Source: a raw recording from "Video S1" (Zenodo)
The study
The authors film centrosomes, centrioles and gamma-tubulin (TUBG1) in living U2OS osteosarcoma cells. They use a line in which an shRNA lowers endogenous gamma-tubulin by about 40-50% and an shRNA-resistant TUBG1-GFP compensates. Other videos add RFP-centrin 2 or Cas9 with a TUBG1 guide RNA; this one has neither.

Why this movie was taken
It is the live view of the gamma-tubulin meshwork in the TUBG shRNA + TUBG1-GFP line. Single grey panel: TUBG1-GFP, labelling centrosomes and the meshwork. Yellow marks were drawn by the authors: arrows point to centrosomes, arrowheads (only some frames) to what they identify as gamma-tubules, i.e. gamma-tubulin fibres. There are 51 frames, one every 5 min, 0 to 250 min (the authors say 255 min); no printed clock, scale bar or known pixel size. No stimulus is recorded. Each frame is a maximum-intensity projection of 10 confocal planes 1 µm apart, so depth is lost. It is a JPEG-compressed, background-subtracted presentation video, apparently an enlarged crop; the brightest spots are saturated, and single-frame whole-image brightness jumps of about 20-25% are probably display scaling.

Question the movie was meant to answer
How are the centrosomes and the gamma-tubulin meshwork arranged in these cells, and do their position or appearance change over about four hours?

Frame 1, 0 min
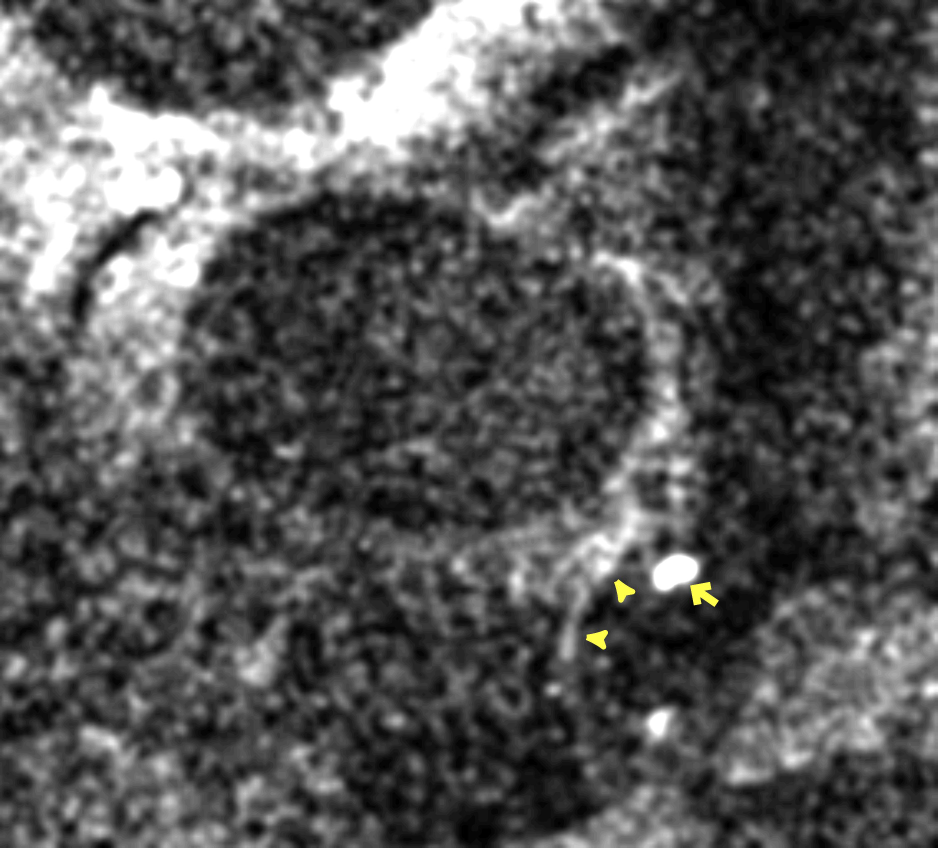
This is an interphase U2OS cell in which TUBG1-GFP largely stands in for depleted endogenous gamma-tubulin. Gamma-tubulin is best known from ring complexes that template microtubules. The centrosome, a centriole pair wrapped in pericentriolar material, concentrates these complexes, while a larger pool stays in the cytoplasm. The authors propose that some of that pool also assembles into fibres, gamma-tubules, forming a meshwork that links cytoplasm, nuclear envelope and centrosome. The movie asks whether this arrangement holds or shifts over four hours without a recorded stimulus.

At the start, the nucleus is intact: a large oval region poor in TUBG1-GFP, with no sign of a mitotic spindle. Gamma-tubulin borders it unevenly, gathering into a band along the side facing the centrosome. The centrosome lies just outside that band as one compact, slightly elongated body, perhaps two centrioles too close to resolve. From the band, a thin strand marked as a gamma-tubule runs away from the nucleus, passing near the centrosome without visibly joining it; in a projection, even the nearness could be partly overlap. A smaller, unmarked focus farther from the nucleus could be a separated centriole, another cell's centrosome or a gamma-tubulin cluster. The much brighter cytoplasm on the opposite flank probably reflects thicker or overlapping cells, or higher expression.

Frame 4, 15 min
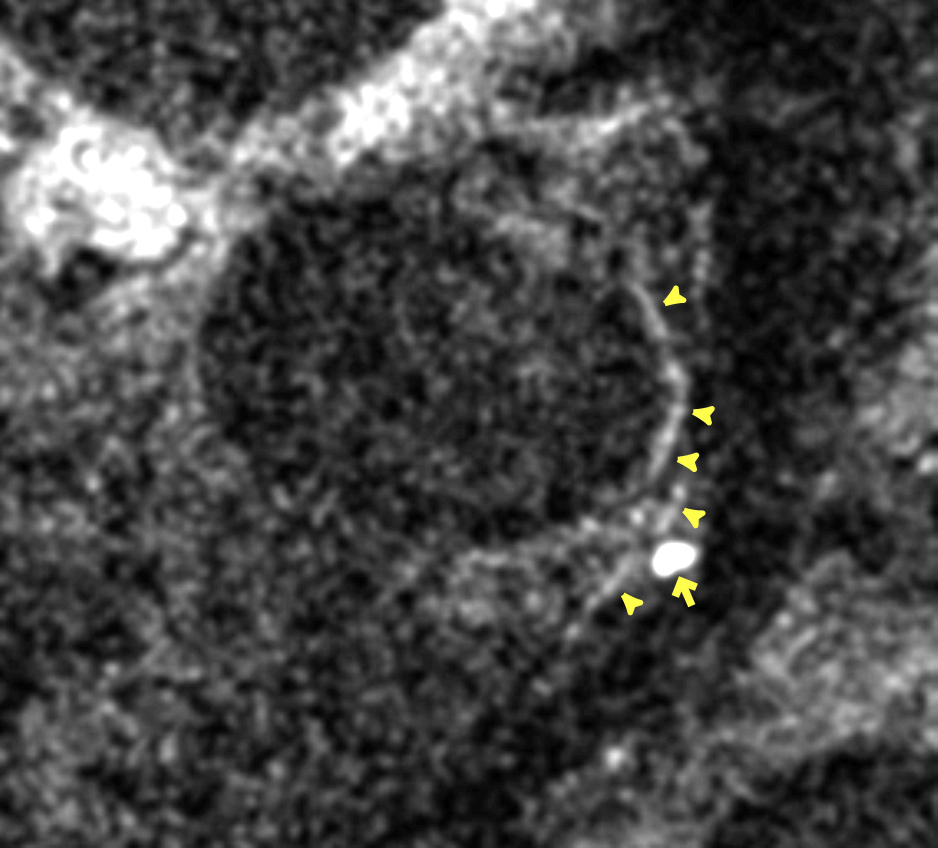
The centrosome holds its place while the gamma-tubulin around it rearranges within minutes. It shifts only slightly toward the nucleus and stays one compact body beside an intact nucleus. Along the facing nuclear edge, the broad, patchy band thins by 10 min and by 15 min resolves into a narrow, nearly continuous line, with grains reaching almost to the centrosome. This could be gamma-tubulin gathering into a fibre on the nuclear envelope, as the authors' marks imply, but an envelope sheet turning edge-on would look similar. The strand leading away from the nucleus bends, then straightens, so it is flexible or turning over.

The smaller focus drifts away from the centrosome over the first 10 min and is dimmer by 15 min, which argues against a tight tether between them. On the opposite flank, a widening dark gap separates this cell from bright cytoplasm that draws into a rounded lobe, probably a neighbour's edge retracting.

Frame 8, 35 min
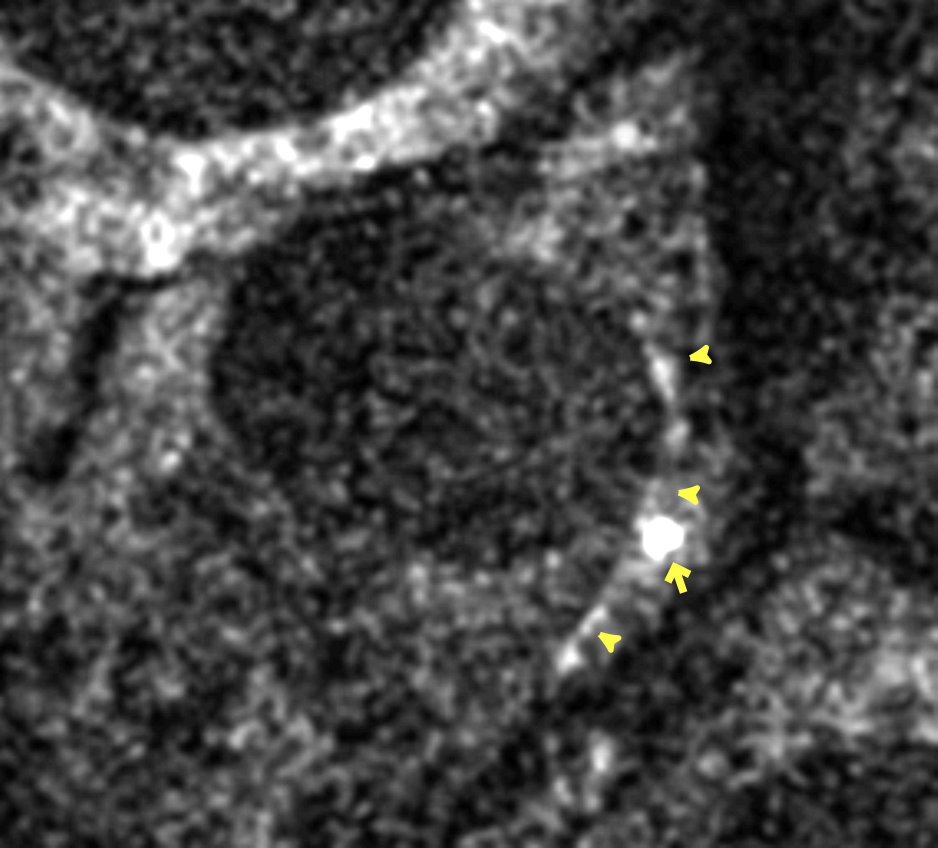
The centrosome is now aligned with gamma-tubulin on both sides instead of lying beside it. It shifts slightly toward the nucleus and looks rounder by 35 min, perhaps because the centriole pair has tilted. Around it, TUBG1-GFP forms a diffuse cuff that merges with the outward strand, which is faint at 20-25 min, then returns brighter with a dense far end. This fits the authors' idea of a fibre linking envelope and centrosome, though a projection cannot prove attachment.

The line on the nuclear edge blurs, sharpens at 30 min, then breaks into short segments. Gamma-tubulin there may be exchanging or bundling, or the envelope may be moving through focus. The smaller focus persists, elongated and at nearly the same place, so its earlier drift has not continued and says little about tethering.

The neighbour's bright lobe flattens back out, so its edge was fluctuating, not steadily retracting, while a new dark gap opens beside this cell's cytoplasm.

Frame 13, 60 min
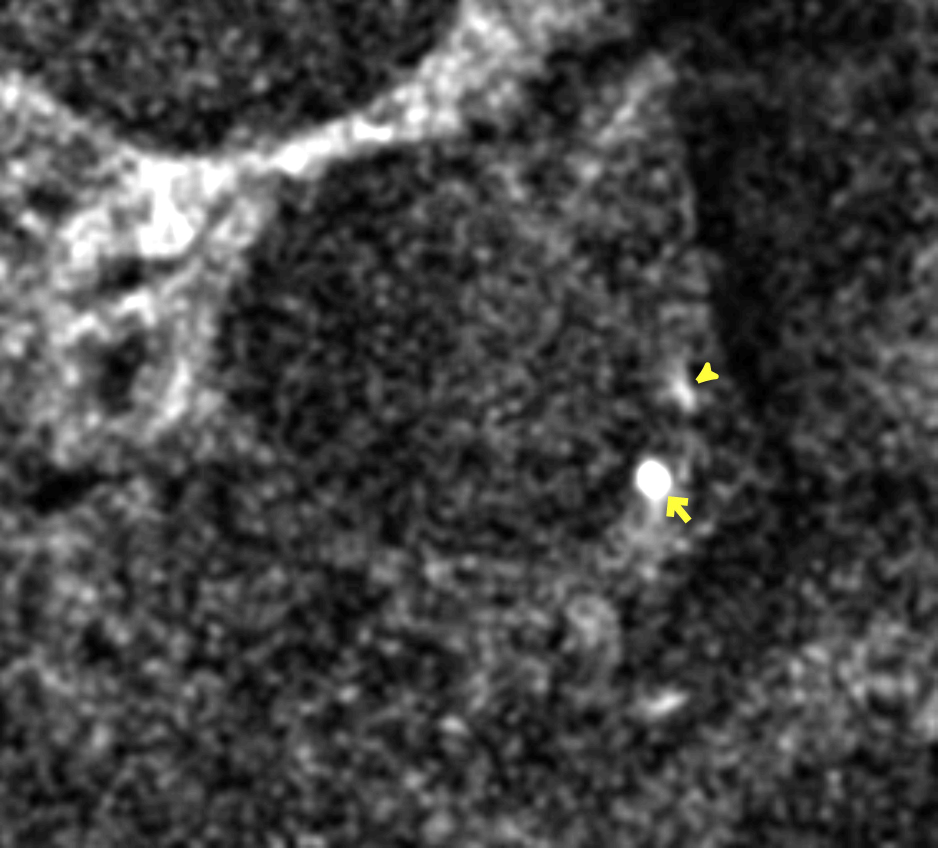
The centrosome has begun to travel, creeping along the nuclear edge toward the gamma-tubulin line. It advances in every frame, with slightly larger steps after 45 min, and stays a single compact body. The small focus and the neighbour's nucleus do not follow one common path, so a stage shift alone is unlikely. Dynein or other microtubule forces could pull it, as in other cells, but nuclear rotation could contribute.

Before the larger steps, gamma-tubulin on the nuclear edge, the centrosome and the outward strand align almost continuously at 40-45 min. By 50 min the strand is no longer distinct and a diffuse cuff trails the centrosome; by 60 min a short segment remains ahead on the edge. The alignment fits the authors' idea of a guiding fibre, but fibre loss could equally be a consequence of movement or a change in focus.

The smaller focus, if the same object, also shifts, mostly between 45 and 50 min. On the opposite flank, the cytoplasm between the nuclei narrows while the gaps keep remodelling.

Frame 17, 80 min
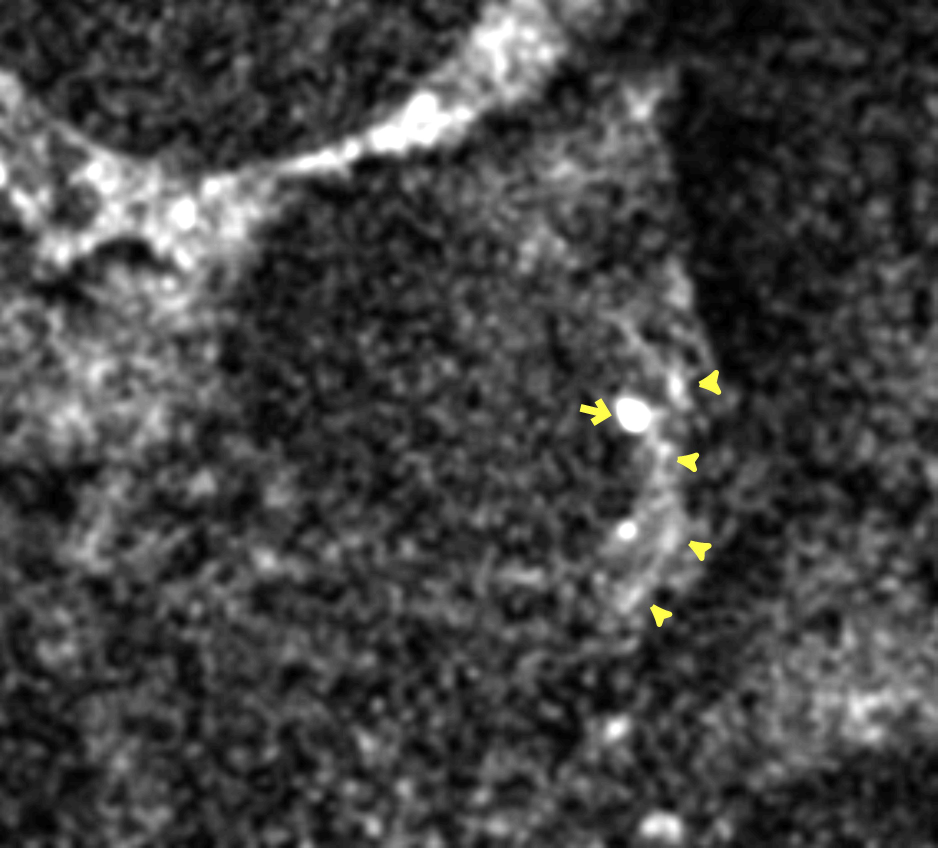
The centrosome keeps travelling along the nuclear edge, and its gamma-tubulin surroundings have reassembled into an arc. It advances in every frame as one compact body, faster than before 60 min; the apparent jump at 65-70 min is partly a shift shared with the nucleus, so its own pace is fairly even. It closes on the short segment ahead, which stays at nearly the same place. If that segment is fixed to the envelope, the centrosome is moving relative to the nucleus, so rotation alone is less likely.

Behind it, the diffuse cuff thickens, becomes a band by 75 min and by 80 min forms a nearly continuous curved path on the centrosome's outer side. The earlier loss of a distinct fibre was therefore temporary. The arc could be a track in the authors' sense, but gamma-tubulin gathering in the centrosome's wake or perinuclear cytoplasm coming into focus could look similar.

A small spot glimpsed behind the centrosome at 70 min is sharp at 80 min, perhaps a gamma-tubulin cluster; centriole separation is unproven. The older, smaller focus wavers without following. On the opposite flank, cytoplasm fills much of the lower gap.

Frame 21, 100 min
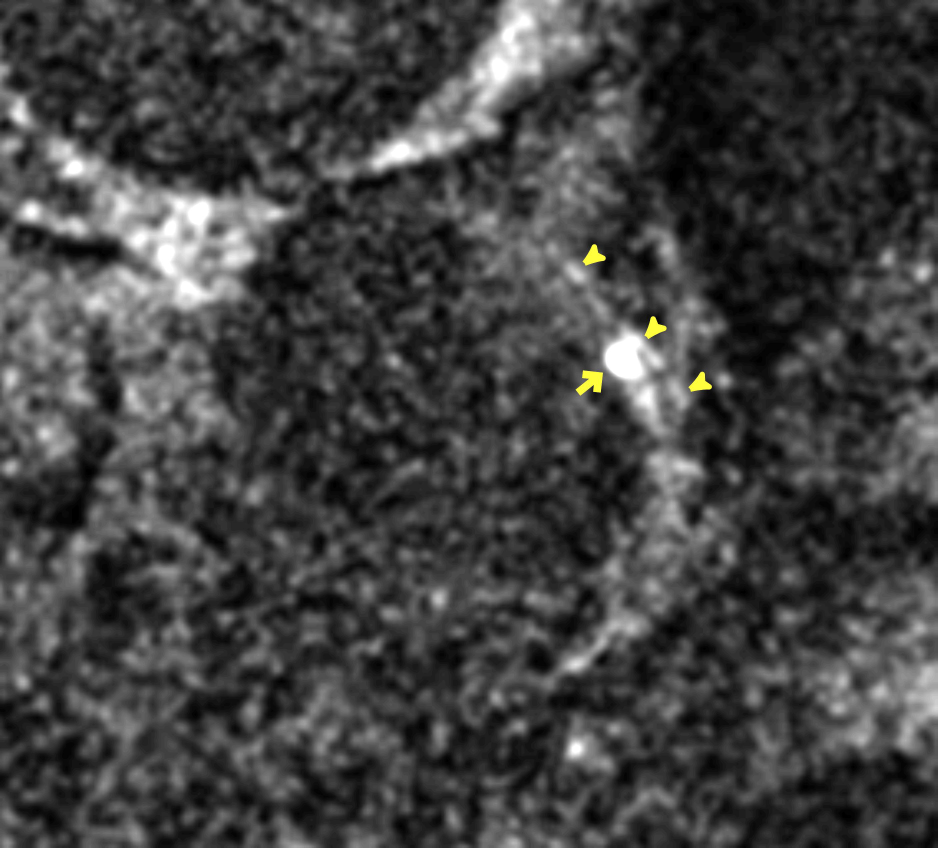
The centrosome keeps migrating along the nuclear edge while the gamma-tubulin arc around it comes apart and re-forms. It advances in every frame at a fairly steady pace once shifts shared with the nucleus are allowed for, and passes the site of the short segment that lay ahead of it at 80 min. That supports movement relative to the surrounding meshwork, although nuclear rotation could still contribute.

The arc becomes patchy at 85 min and beaded by 95 min, yet the centrosome does not stop. Either no continuous fibre is needed for motion, or one persists below detection. By 100 min a thin strand extends ahead from the centrosome, and two strands trail it, converging toward the rear arc. The arc ends in a sharp line that leaves the nuclear edge and runs out into the cytoplasm, so not all of this meshwork lies on the envelope. The rest resembles the authors' proposed track, but microtubules, unlabelled here, could provide the force.

The sharp spot behind the centrosome is lost at 85 min, and a similar one appears in nearly the same place at 95 min. It does not follow the centrosome, which favours a cluster that comes and goes over a separated centriole. The older focus, inconspicuous at 85 min, later reappears and lies farther behind by 100 min. Between the neighbouring nuclei, the bright cytoplasmic bridge thins.

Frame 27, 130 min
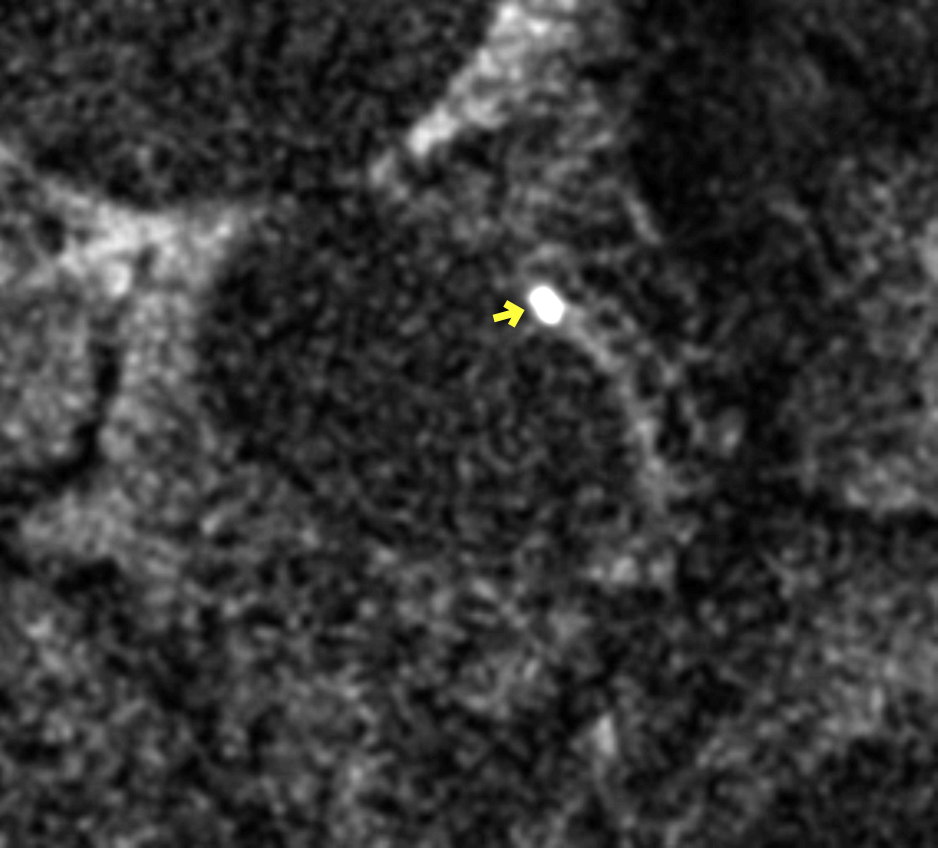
The centrosome continues along the nuclear edge with its gamma-tubulin now concentrated behind it. It moves farther in every frame, fastest at 115-120 min, although most of its step at 105-110 min is shared with the nucleus. It looks elongated from 120 min. Its centriole pair may be tilting or separating slightly, but two bodies are not resolved.

Behind it, the patchy arc becomes a nearly continuous band along the nuclear edge by 110 min, splits into roughly parallel strands at 115 and 125 min, and by 130 min is a single shorter tail meeting the centrosome. At 110 min the nuclear rim and a marked rear strand are separate lines: the strand leaves the rim and runs into the cytoplasm, and at 120 min it is long and straight. Such a course suits a cytoplasmic fibre better than an envelope edge. The strand ahead at 100 min is no longer distinct after 115 min, yet movement continues. That weakens the idea of a visible track ahead being required; the tail could be a supporting fibre, as the authors' model might suggest, or material gathered in its wake.

Gamma-tubulin outlines more of the intact nucleus at 110 min, perhaps as its rim enters focus. On the opposite flank, a gap rounds out at 110 min, then becomes a cleft, separating this cell's perinuclear cytoplasm from its neighbour. The small focus fades and returns without following the centrosome.

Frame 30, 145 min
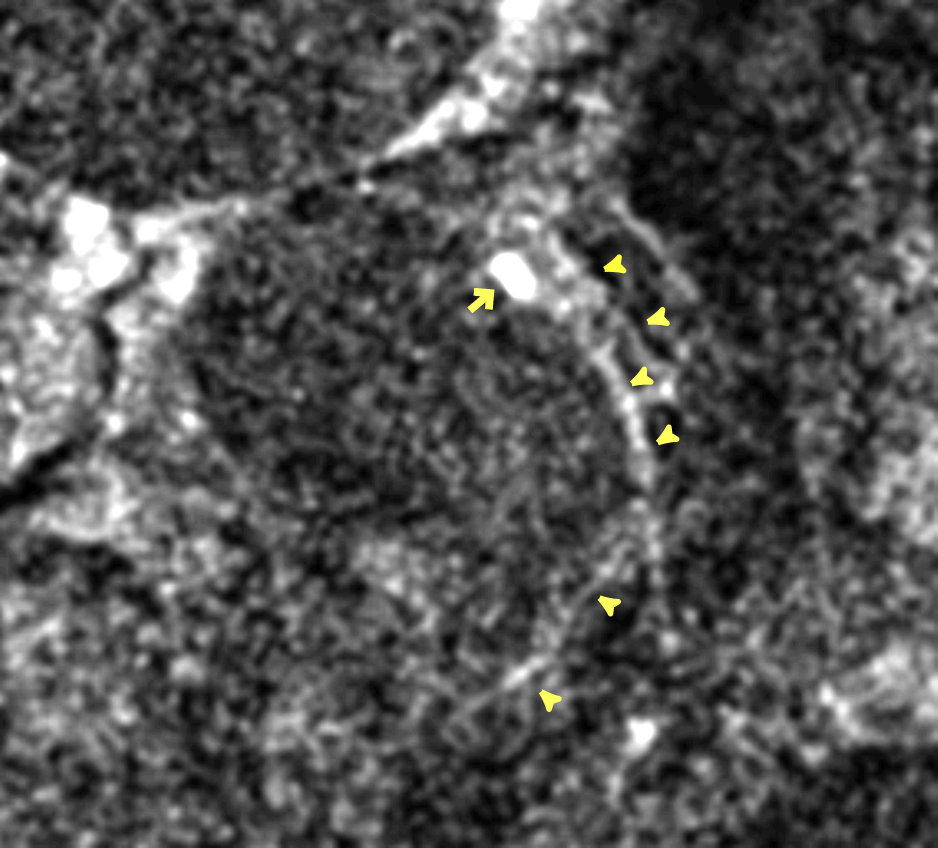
The centrosome keeps migrating as gamma-tubulin reassembles into a long arc beside much of this side of the nucleus. The centrosome advances in every frame at a nearly constant pace; the longer step at 140-145 min is partly a shared shift of the cells. It remains one elongated body, so separated centrioles are still not shown.

By 135 min the shorter tail has given way to two roughly parallel strands, one hugging the nuclear edge and one outside it, while a fainter strand far behind the centrosome leaves the nuclear edge and runs obliquely into the cytoplasm. The outer and rear strands weaken at 140 min, then are clear again at 145 min, a brighter frame. The inner strand's repeated alignment with the nuclear contour fits an envelope-associated meshwork, whereas the rear strand's divergence shows that part of it lies away from the projected envelope. Focus and display scaling could contribute to the flicker. Grains also lie beside and ahead of the centrosome, so its gamma-tubulin no longer merely trails it; whether they guide it remains unproven.

On the opposite flank, the cytoplasm narrows to a rim, then broadens again, while bright lumps gather near the junction with neighbours, probably from thickening or ruffling cell edges.

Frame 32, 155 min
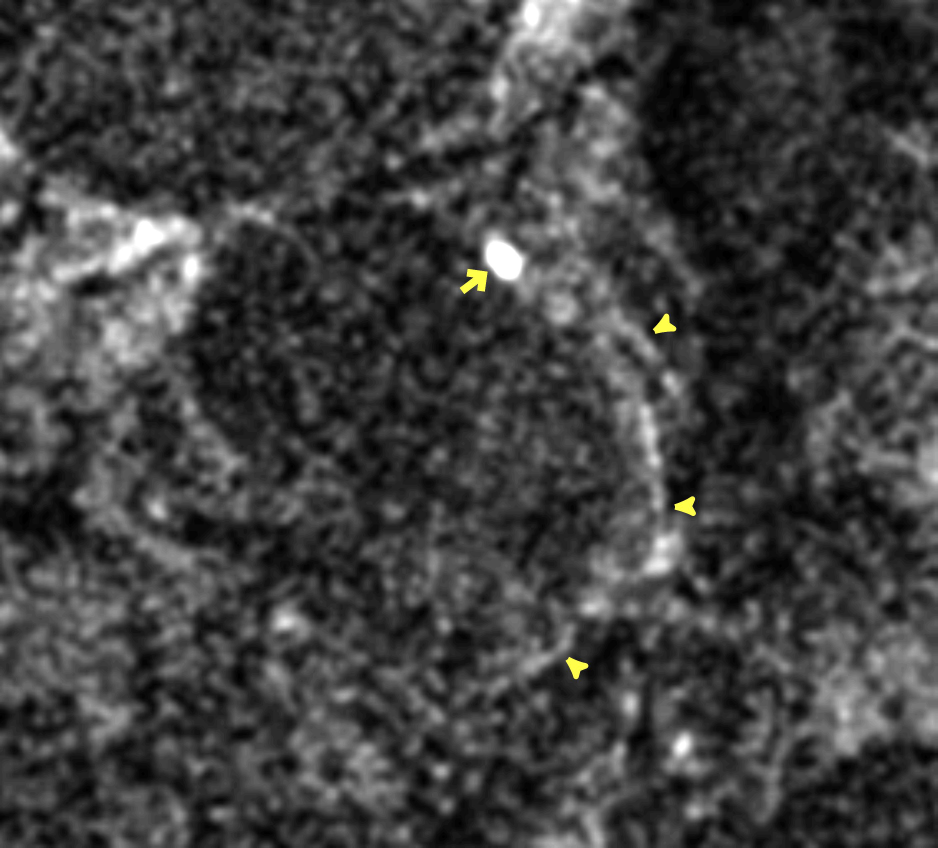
The centrosome keeps moving along the nuclear edge, while the gamma-tubulin arc behind it consolidates and then loosens nearest to it. Its step looks small at 150-155 min only because the nuclei and cytoplasm shift together the opposite way; relative to them it travels about as far as in the preceding five minutes. It remains one compact, elongated body.

At 150 min the two roughly parallel strands have given way mainly to one band, running from the centrosome along the nuclear edge to a sharp bend, where the rear strand leaves the nucleus for the cytoplasm. By 155 min the stretch beside the centrosome is patchy and the band looks forked again, but the line farther back persists and a dense knot stays at the bend. That distant part therefore seems more stable over these ten minutes, perhaps anchored where the two lines meet. The loosening beside the centrosome does not slow it, which again suggests that it does not need one continuous visible fibre.

The small focus drifts farther away, independently of the centrosome. On the opposite flank, the bright lumps merge into a smoother lobe and the cleft partly closes, so neighbouring cell edges keep remodelling; some dimming may be display scaling.

